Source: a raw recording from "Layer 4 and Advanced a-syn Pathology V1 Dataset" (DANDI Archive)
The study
Alpha-synuclein preformed fibrils, which seed Lewy-like aggregates, were injected into mouse primary visual cortex (V1). Neuronal calcium was then imaged in vivo, in layer 4 at 3-6 months and in other mice at an advanced stage.

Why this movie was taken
It is one of many runs collected to follow V1 activity after injection. Live Scnn1a-Cre:GCaMP8s mouse 1459, 4 months after injection; the file does not say whether it received fibrils or was a control. Two-photon imaging of GCaMP8s, mainly in layer 4 excitatory neurons; it brightens when they fire and does not label aggregates. The run is labelled DG, read as drifting gratings; stimulus times are not stored. Left: fluorescence, fixed contrast. Right: same field, dF/F above each pixel's 30th percentile in this clip, black 0% to white +52%; decreases are not shown, fine speckle is noise and embossed edges are tissue motion. 150 frames, 0.4 s apart, each averaging four raw frames (10 Hz), so brief events are blurred. The clip is a 60 s excerpt of a 1500-frame recording. Frames were rigidly aligned and smoothed; bleaching is uncorrected. Spatial scale not recorded; the picture may be rotated or mirrored. The excerpt was not chosen for its content.

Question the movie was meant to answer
Which cells in the field change in fluorescence during the run, when, how strongly, and are any changes shared between cells?

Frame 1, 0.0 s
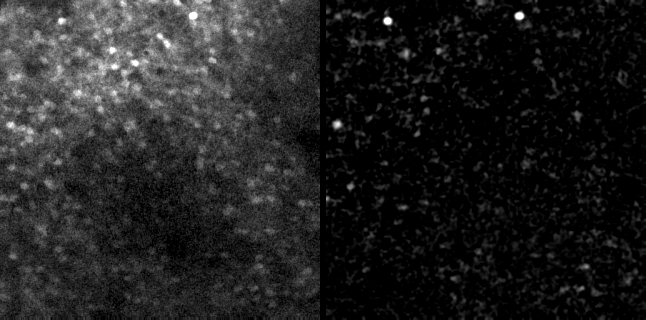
These are excitatory neurons of mouse primary visual cortex, mostly in layer 4, where thalamic input carrying retinal signals first drives the cortical circuit in force. When a cell spikes, calcium enters through voltage-gated channels and binds GCaMP8s, so its soma brightens quickly and then fades over hundreds of milliseconds as calcium is cleared. Neighbouring layer 4 cells share thalamic and recurrent input, yet in mouse V1 they typically prefer different orientations in a salt-and-pepper mix, so a grating should recruit scattered subsets, while arousal or locomotion could shift many cells together. The study asks whether alpha-synuclein pathology alters this activity; this mouse's treatment is unknown and aggregates are unlabelled.

At this moment the population is mostly quiet, with firing confined to a few cells. Two well-separated somata in the densely labelled zone stand far above their own baselines, a third near that zone's edge is clearly raised, and a fourth beyond it weakly so. Many other bright somata show no dF/F rise, so their brightness probably reflects indicator expression or resting calcium rather than current spiking. The dim, cell-poor area probably reflects vessel shadowing, weaker expression or tissue outside layer 4; it cannot be read as neuron loss.

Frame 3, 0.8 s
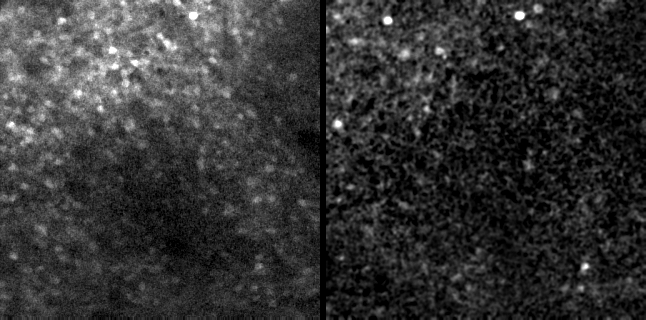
More layer 4 cells are joining in while the earlier active ones stay raised. The two strongest somata remain above the top of the dF/F scale for 0.8 s. Because GCaMP8s fades within hundreds of milliseconds, this probably means repeated spiking, although clipping could hide a decay, and one of the pair already looks dimmer in raw fluorescence. The third cell dips slightly, then brightens again, consistent with renewed firing.

A distant soma in the sparser region and another within the dense zone brighten by 0.4 s and hold, and a weaker one beside one of the strongest pair rises by 0.8 s. These recruits are scattered, as salt-and-pepper tuning would predict, but without stimulus times they cannot be called grating responses. The weak fourth cell sinks into the background.

A faint, diffuse rise also spreads across the field, clearest in the dense zone. It could be shared neuropil activity, perhaps from arousal, but a small focus shift or signal drift would look similar.

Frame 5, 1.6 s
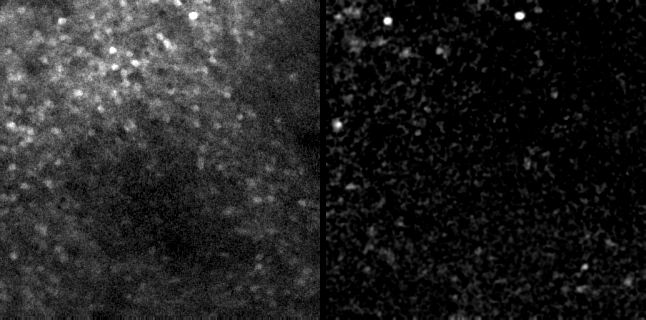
The population is settling back towards quiet, with sustained activity narrowing to a few neurons. The two strongest somata stay at the top of the dF/F scale, now for 1.6 s. That outlasts the decay of a single brief GCaMP8s event, so continued spiking is the likeliest cause, though clipping hides whether their rates change. The third cell stays strongly raised and dims only slightly by 1.6 s.

The recruits are less persistent. The distant soma holds through 1.2 s, then fades by 1.6 s, the dense-zone soma weakens, and the one beside the strong pair is largely lost. Calcium clearance after firing slows or stops would explain this, but the falling background contributes to the weaker losses.

The diffuse signal drops across the field, including cell-poor tissue, within 0.8 s. Such quick reversal argues against slow drift or bleaching; it fits a brief shared neuropil event or a transient focus shift, which this clip cannot separate.

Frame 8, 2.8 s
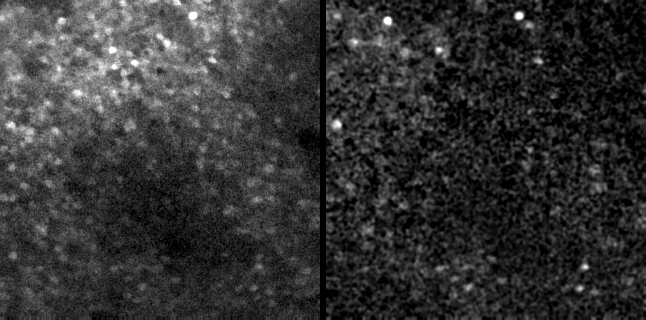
The population becomes active again: the persistent neurons keep firing and scattered cells rejoin them. The two strongest somata remain at the top of the dF/F scale, now for 2.8 s, and the third stays strongly raised. Separate spike bursts, each refilling calcium before the last clears, would produce this as well as steady firing would.

The dense-zone soma that had weakened brightens sharply by 2.0 s and stays up through 2.8 s, so it has probably fired again. Another soma nearby rises with it, and one at the dense zone's edge follows by 2.4 s. In the sparser region, the distant soma stays detectable and a close neighbour strengthens. These cells overlap in time but differ in onset and strength, which fits shared drive onto differently tuned neurons, though it does not prove it.

The diffuse signal also returns, first in the dense zone at 2.0 s, then across cell-poor tissue by 2.4 s. That early dense-zone bias favours some neuropil activity, but the later field-wide rise could still be a focus change and would inflate weak somatic rises.

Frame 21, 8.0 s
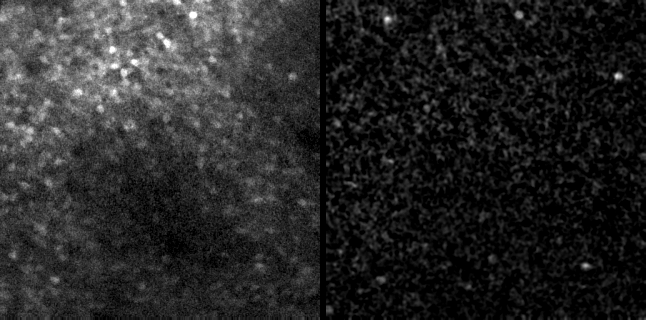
The long-active neurons wind down while other cells take brief turns. The two strongest somata finally leave the top of the dF/F scale, one from about 6.0 s and the other after 6.8 s, and both remain raised at 8.0 s. Raw fluorescence shows that the second was already tapering under the clip, from roughly 70% above baseline near 4 s to 54% by 6.4 s and 35% by 8.0 s. The third persistent neuron fades from 4.4 s and is weak by 8.0 s. These declines last seconds, longer than GCaMP8s decay alone, so firing probably tapers rather than stops abruptly.

One soma appears at 3.6 s, peaks near 4.8 s and is largely gone by 6.0 s. Others rise by 5.2, 6.4 and 7.2 s, the last beyond the dense zone and still strong at 8.0 s. A sparse-region neuron fades by 5.6 s, then rebrightens by 6.4 s, indicating renewed firing. This staggered turnover argues against one synchronous response, though successive gratings recruiting different cells could look similar.

The diffuse signal rises twice: at 5.6 s mainly on one flank of the field, in dense and sparse tissue alike, then evenly everywhere at 6.8 s. The uneven first rise fits local neuropil activity better than a brightness change across the whole image.

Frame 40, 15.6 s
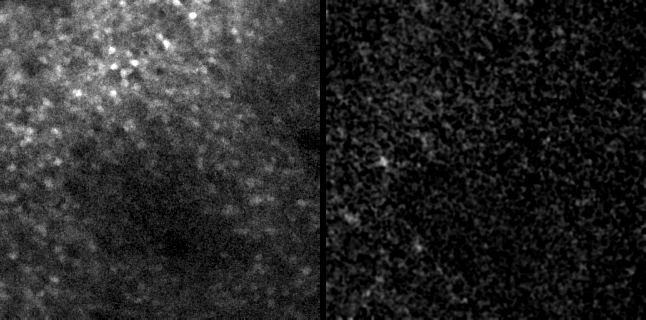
The active group falls silent between two deep population lulls, and then a few different neurons start firing. The soma beyond the dense zone fades through 9.2 s. The last of the two strongest cells and the sparse-region neuron fade through 10.4 s and are near baseline by 12.0 s, as expected when spiking stops and calcium is cleared.

The lulls are not continuous. The diffuse signal dips about 7% below baseline at 8.8 s, climbs to a broad peak at 11.2 s, when a few sparse-region somata brighten for under a second, then reaches its lowest point so far at 13.2 s. Raw somata stay sharp and in register at 13.2 s, so a shared drop in neuropil activity explains this better than a focus change, though weak somatic activity could be hidden.

The field recovers by 14.8 s and another set of cells joins. A soma on the dense zone's far side fires one short burst from 14.4 s, peaking at 14.8 s and weakening by 15.2 s. A soma bordering the dense zone climbs steadily from 14.8 s to its peak at 15.6 s, probably with accumulating spikes. Two weaker cells toward sparser tissue are also raised. Again few neurons take part.

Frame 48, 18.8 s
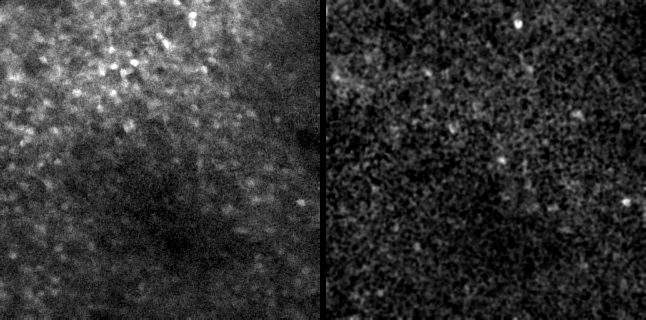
A new set of neurons fires, this time nearly together. After a field-wide low at 17.6 s, when one dense-zone soma was already starting to rise, that soma reaches the top of the dF/F scale by 18.4 s and stays high at 18.8 s. Its immediate neighbour, also bright in raw fluorescence, shows no comparable rise, so local spiking explains this better than a focus shift. By 18.4 s a sparse-region soma and one bordering the dim area also brighten and hold, while another dense-zone cell peaks and then weakens.

The diffuse signal climbs with them, even in cell-poor tissue. Field-wide peaks have now come near 2.8, 6.8, 11.2, 14.8 and 18.8 s, about 4 s apart. A repeating visual stimulus would probably impose such a rhythm on both neuropil and tuned somata; arousal would not be expected to keep such regular time. Stimulus times are not stored, so the link is inferred. A few crescent-shaped rises remain less certain than the round somatic ones.

The earlier bordering soma fades by 16.0 s, returns at 17.2 to 17.6 s and is weak again by 18.8 s, consistent with separate short bursts. A weak cell toward sparser tissue remains detectable in most frames.

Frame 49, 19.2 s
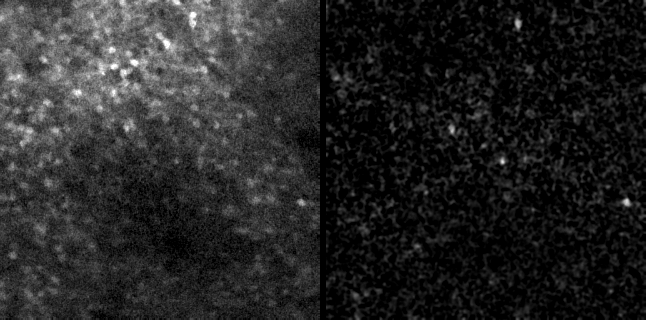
The near-simultaneous burst of activity breaks up within 0.4 s, leaving only a few neurons clearly raised. The dense-zone soma that had reached the top of the scale dims sharply, and it loses more than the surrounding tissue does, while its neighbour stays bright in raw fluorescence. A stop or slowing in its spiking, followed by GCaMP8s decay, is therefore likely. The sparse-region soma and the one bordering the dim area barely weaken, and a cell at the dense zone's edge persists. These cells probably fired longer or more recently, so a roughly shared onset did not bring a shared offset.

The weaker dense-zone and flank cells sink to near background as the diffuse signal drops by 6 to 8% of baseline fluorescence, with a smaller fall in cell-poor tissue. Their loss could be that falling background rather than their own silence. The tissue stays in register and somata stay as sharp as before across this step, so fading neuropil activity is the likelier cause, although a few stretched outlines remain uncertain.

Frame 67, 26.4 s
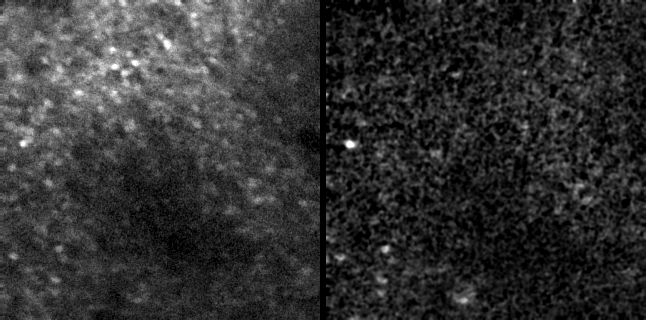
The earlier group falls silent and different neurons take over, again in ones and twos. The dense-zone soma that dimmed at 19.2 s rebrightens at 20.4 s, holds through 21.6 s and fades to a weak trace by 22.4 s, so it probably fired a second bout. From 20.8 to 21.6 s three other somata flare briefly while the surrounding signal is low: one near that cell, one in sparse tissue, and one on the dense zone's flank that peaks at 21.6 s. A rising background cannot explain them, so each probably fired one short burst.

At 24.4 s a soma on the opposite flank jumps from baseline to the top of the scale within 0.4 s, bright in raw fluorescence too, and it is still there at 26.4 s, suggesting sustained or repeated spiking. A few sparse-region neurons join by 26.4 s.

The diffuse signal rises from 23.2 to 24.0 s without clear somatic recruitment, then again, more broadly, at 26.4 s. Raw somata are softer at 26.4 s and the tissue jitters from 24.8 s onward, so motion may contribute alongside neuropil activity, making the weaker recruits less certain.

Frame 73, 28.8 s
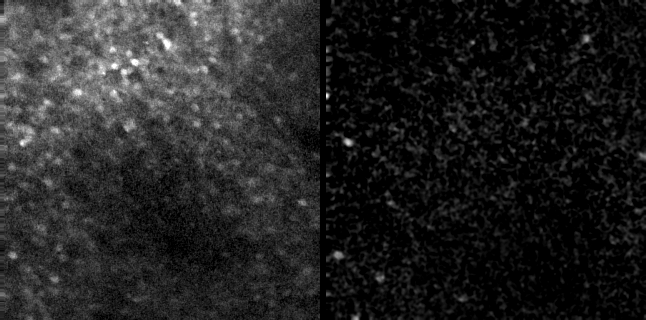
The sparse-region neurons that began to rise at 26.4 s are probably firing in overlapping but separate bouts, while the sustained flank cell winds down. One of them peaks at 26.8 to 27.2 s, dims by 27.6 s and is essentially lost by 28.0 s. A close neighbour is clearest from about 27.2 s and outlasts it, and a third stays raised throughout. The last two remain visible when the surrounding signal collapses at 28.8 s, so rising background alone cannot explain them, which makes these recruits more convincing than I allowed earlier. The flank soma leaves the top of the scale after 26.8 s but stays raised, consistent with slowed rather than stopped spiking.

A soma near the dim tissue beyond the dense zone emerges by 28.4 s and holds through the collapse, probably a new burst.

The diffuse signal is broad at 26.8 to 27.2 s, then favours the dense zone at 28.0 to 28.4 s, as shared neuropil activity would. Its loss within 0.4 s coincides with a sideways tissue shift, so motion may contribute.

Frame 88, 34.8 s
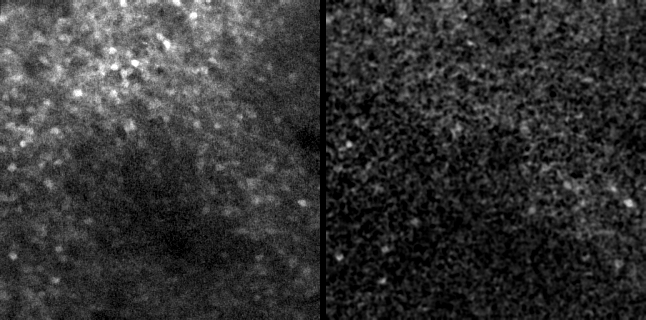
A cluster of neighbouring neurons in the sparse tissue beyond the dense zone rises together, the first spatially grouped event among the otherwise scattered bouts, and it then recurs. At 29.6 to 30.0 s several somata and the neuropil between them form a bright band, while the dense zone stays slightly below its baseline. The band dips at 30.4 s, partly returns at 30.8 s and is nearly gone by 32.0 s. At 33.6 to 34.0 s the same strip brightens again, about 4 s after the first event and again far more than the dense zone. Two appearances in one place make a chance focus shift less likely; shared local input, perhaps from one part of visual space, would probably do this.

The sustained flank cell stays detectable even in the field-wide low at 32.8 s, so it probably kept firing weakly or in repeated bursts. The soma near the dim tissue holds through 30.8 s, then fades.

At 33.6 s a soma on the far side of the sparse tissue and a previously active sparse-region cell also brighten sharply. After a one-frame drop at 34.4 s the diffuse signal returns everywhere at 34.8 s, in the dense zone as strongly as in the strip, and the far cell is strong again.

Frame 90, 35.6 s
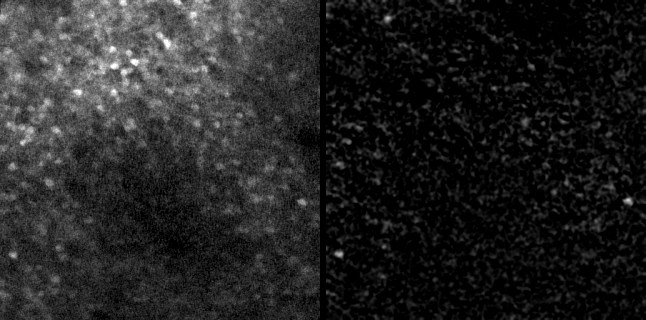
The shared signal collapses while two well-separated neurons in the sparse tissue keep their calcium high, so their activity is separating from that of the population. The far cell stays strong through 35.6 s, about 2 s after it first brightened, which probably needs sustained or repeated spiking rather than one brief burst. A sparse-region soma on the opposite side holds a steady level from 34.8 to 35.6 s even as the tissue around it darkens, so it probably keeps firing too. A dense-zone soma that rose with the field at 34.8 s also outlasts it, a more tentative recruit.

Other cells drop out. The sustained flank soma, raised since 24.4 s, weakens at 35.2 s and loses about a third more by 35.6 s, so an 11 s period of high calcium seems to be ending. Two sparse-region neurons fade to traces. Calcium clearance could explain this, but falling background contributes.

The diffuse signal falls in two steps, most visibly in the dense zone. Waning neuropil activity would do this, though a small tissue shift by 35.6 s leaves a focus change possible.

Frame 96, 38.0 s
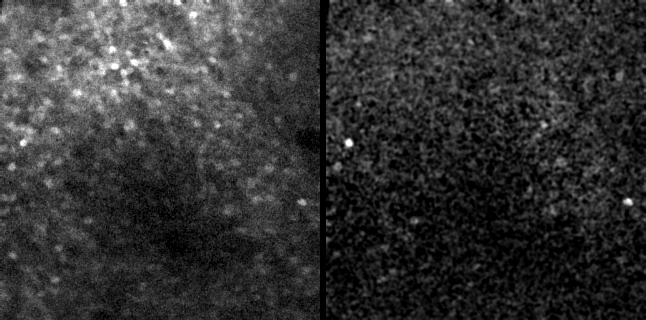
The population reaches another lull, then the sustained flank neuron restarts abruptly ahead of any wider recovery. Its calcium is at or near baseline from 36.0 to 36.8 s; by 37.2 s it jumps back to near the top of the scale while its surroundings remain dark. Local spiking is much likelier than a field-wide focus change, and the same cell being recruited twice points to a property of that neuron or its input. It stays strong through 38.0 s, suggesting sustained or repeated firing.

The two separated cells that had outlasted the last shared decline both dim at 36.0 s. One is lost by 36.4 s, as calcium clearance after spiking would produce, while the other leaves only a weak signal until it brightens again from 37.6 s, probably with a new burst.

The diffuse signal is about 9% below baseline in the dense zone at 36.8 s and returns only after the flank cell. At 37.6 s it is faintly raised in and beside the sparse strip that brightened at 29.6 and 34.0 s, then at 38.0 s it is strong across the dense zone and beyond. Local input arriving before broader neuropil activity could produce this order, but a tissue shift by 38.0 s leaves motion possible. A few weak somata rise with it, less certainly.

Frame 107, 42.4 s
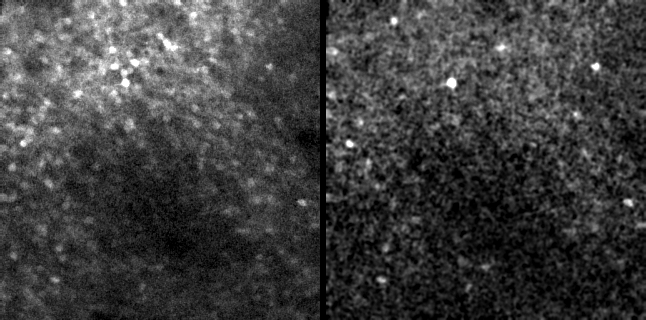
One flank neuron keeps firing almost independently of the population, and by 42.4 s a scattered group joins it in the broadest event since the opening seconds. That neuron has now stayed strongly raised for about 5 s, including at 40.8 s, when the diffuse signal halves in the dense zone and vanishes from cell-poor tissue. GCaMP8s decay alone cannot sustain this, so its spiking is probably continuous or repeated. The rebrightened sparse-region cell fades to a weaker level from 38.4 s, then strengthens again by 42.4 s, probably with another bout.

Recruitment is staggered. A lower sparse-region soma is raised from 39.6 s, and one in the upper dense zone emerges from 40.0 s and strengthens. Another dense-zone soma is already strong at 41.6 s and tops the scale at 42.0 to 42.4 s, while its bright neighbours do not, which favours local spiking over a focus shift. A cell bordering the dim area tops the scale by 42.4 s, and weaker dense-zone cells appear.

The diffuse signal peaks at 40.0 s, dips at 40.8 s without emptying the dense zone, then climbs to its highest level so far at 42.4 s, 16% above baseline there. Shared drive could raise both neuropil and somata, though motion edges at 38.8 s and streaks at 41.6 s leave the weaker rises uncertain.

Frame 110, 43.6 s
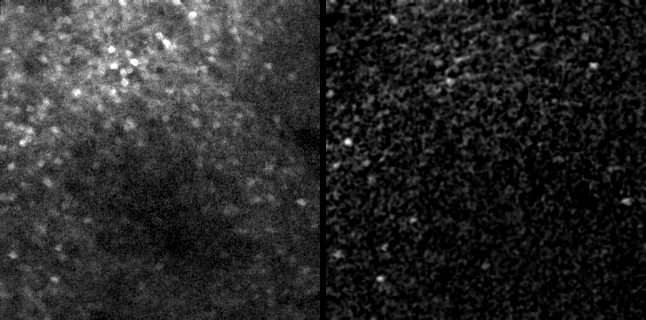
The scattered group that had just formed is breaking up, and the neurons drop out at different times. The dense-zone soma that topped the scale at 42.4 s declines stepwise to a modest rise by 43.6 s, as expected when a short burst ends and GCaMP8s calcium is cleared. The cell bordering the dim area stays at the top of the scale through 43.2 s before weakening, so its spiking probably lasted longer. The sparse-region cell peaks near 42.8 s, then fades. Another soma joins for a single frame at 42.8 s, so recruitment and loss overlap.

Two cells resist the collapse. The persistent flank neuron is now strongly raised for over 6 s, and the lower sparse-region soma tops the scale at 43.2 s and still stands out at 43.6 s. Continued or renewed spiking is likely in both.

The diffuse signal stays broad at 42.8 and 43.2 s, then falls within 0.4 s to about a third of its peak in the dense zone and to near baseline in cell-poor tissue. Waning neuropil activity could do this, but the tissue shifts at the same step and motion edges surround the bright dense-zone somata, so some losses among weaker cells may be exaggerated.

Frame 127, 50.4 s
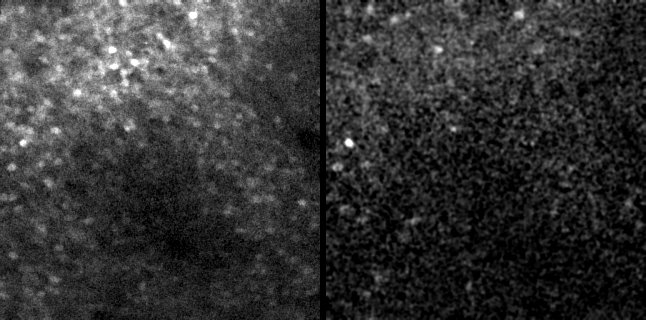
One flank neuron keeps its calcium high through repeated population lulls, while other cells join only for shorter bouts. Its activity is not unbroken: it falls to about half the scale or less at 44.0 to 44.4 s, then returns to the top within 0.4 s at 44.8 s, when the rest of the field is near its low. Over about 13 s it has therefore probably fired in long, closely spaced bouts. Whether this reflects tuning, ongoing state or pathology cannot be told here. The lower sparse-region soma, by contrast, is essentially lost by 44.8 s.

A dense-zone soma brightens by 46.0 s, weakens at 47.2 s, then strengthens at 48.0 to 49.2 s, probably firing again. At 48.4 s a soma bordering the dim area jumps to the top of the scale and a close neighbour of the flank cell brightens with it; a second neighbour follows by 49.2 s. Most weaken by 50.4 s, when a soma at the dense zone's far edge becomes clear.

The diffuse signal peaks near 46.0 to 46.8, 48.4 and 50.4 to 50.8 s, mainly in the dense zone. The grouped onset at 48.4 s coincides with one of these peaks, and the cells then stay raised as the diffuse signal falls at 49.2 s. They probably share input at onset but keep firing, or clear calcium, for different times.

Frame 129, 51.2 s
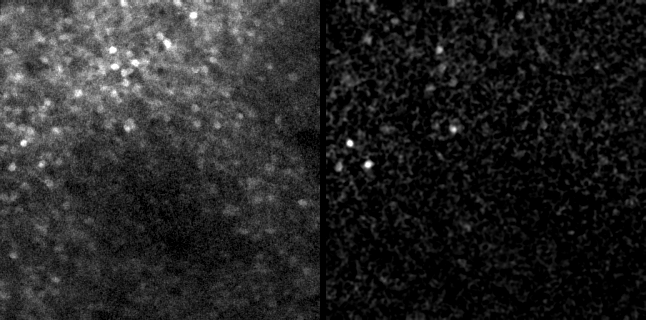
A few neurons around the persistent flank cell are driven again as shared activity falls away. The flank cell stays at or near the top of the dF/F scale, so its spiking probably continues. A close neighbour, faint at 50.4 s, brightens at 50.8 s and nearly matches it by 51.2 s, and the soma bordering the dim area strengthens over the same 0.8 s. Both appear to belong to the group that stood out at 49.2 s, so they are probably starting new bouts. The neighbour also brightens in raw fluorescence while the tissue around it darkens, which favours local spiking.

Other cells do not follow. A second cell beside the flank neuron peaks at 50.8 s and then dims, and the soma at the dense zone's far edge fades, as calcium clearance would produce.

The diffuse signal broadens at 50.8 s, then collapses within 0.4 s. Fading neuropil activity or a focus shift could cause this, and either could exaggerate the weaker losses.

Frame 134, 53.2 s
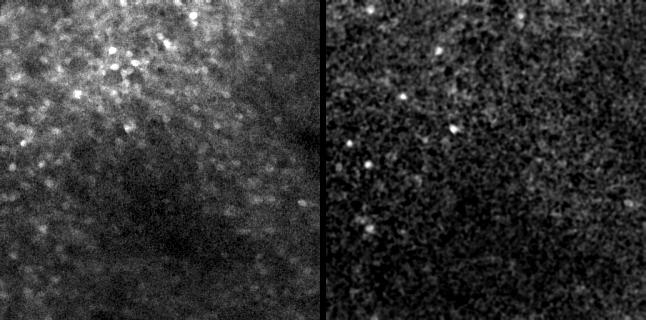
The population passes through another lull and then re-engages, with several neurons starting new bouts as shared activity returns. Almost no tissue exceeds baseline at 51.6 to 52.0 s, yet one of the flank pair stays strongly raised, so its spiking probably continues. Its partner dims by 51.6 s and recovers by 52.8 s, consistent with slowed then renewed firing.

The soma bordering the dim area falls to a trace at 52.0 s, returns at 52.4 s and is near the top of the scale by 52.8 s. An upper dense-zone cell follows a similar dip and recovery. Another dense-zone soma is barely detectable at 52.4 s, then strong by 53.2 s. It brightens in raw fluorescence while other bright somata show no comparable rise, which favours local spiking. A sparse-region cell on the flank joins more weakly.

The diffuse signal returns first in the dense zone at 52.4 s, then broadens. Shared drive could raise both it and these cells, though a focus shift may inflate the weaker rises.

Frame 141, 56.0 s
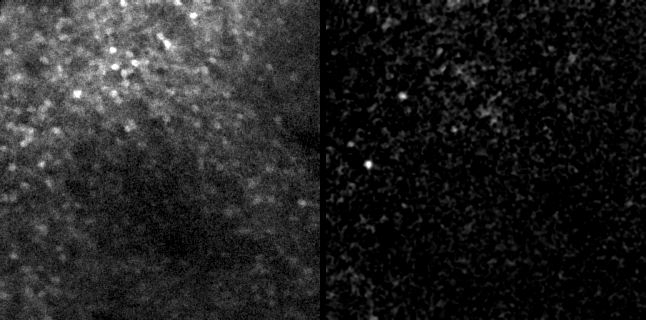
The group that had just re-engaged stays active through one more shared rise, then disbands cell by cell as the population heads into another lull. The diffuse signal is high from 53.2 s and peaks everywhere, cell-poor tissue included, at 54.8 s. The soma bordering the dim area peaks near 53.6 s, then declines stepwise to a faint trace by 56.0 s. The upper dense-zone cell is weak by 55.2 s. One of the flank pair, the neuron active longest, also weakens by 55.2 s and is faint by 56.0 s. These declines over one to two seconds suggest spiking that tapers, with calcium then being cleared.

The other flank cell stays at the top of the scale, and so does the dense-zone soma that joined last, though it dims by 56.0 s. Their continued signal against dark surroundings probably reflects continued or repeated spiking. A soma in the sparse tissue on the far side brightens at 53.6 s, weakens, partly returns at 55.2 s and is lost by 56.0 s, but its smeared shape at 54.0 s makes a second burst uncertain.

The diffuse signal drops by 55.6 s and collapses by 56.0 s, except for faint patches in and beside the dense zone. The tissue holds its position throughout, so waning neuropil activity is the likelier cause.

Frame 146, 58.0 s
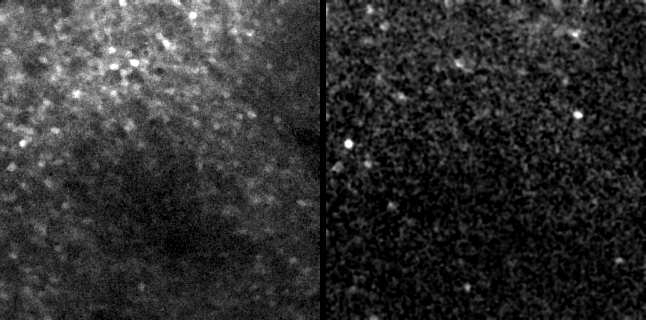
Activity passes back to the long-active flank neuron during the lull, and new cells begin to fire as shared activity returns. That neuron, faint at 56.0 s, reaches the top of the dF/F scale by 56.8 s and stays there, while its partner, which had carried the signal through the lull, dims at 56.8 s, recovers at 57.2 to 57.6 s and weakens again by 58.0 s. The long-active neuron also brightens in raw fluorescence, and its jump comes when the field is almost dark, so a new spiking bout is likely. Its partner probably fires more slowly or intermittently. Their out-of-step timing suggests that even close neighbours need not share the same drive. The last dense-zone recruit fades by 57.2 s, as calcium clearance would produce.

At 58.0 s a soma at the dense zone's opposite border brightens strongly within 0.4 s, and another beyond the zone's upper flank rises with it, probably new bursts. Two dense-zone somata rise more weakly as the diffuse signal returns across the field, strongest in the dense zone. Shared drive could explain this, but the smeared outlines of the weaker rises leave motion possible.

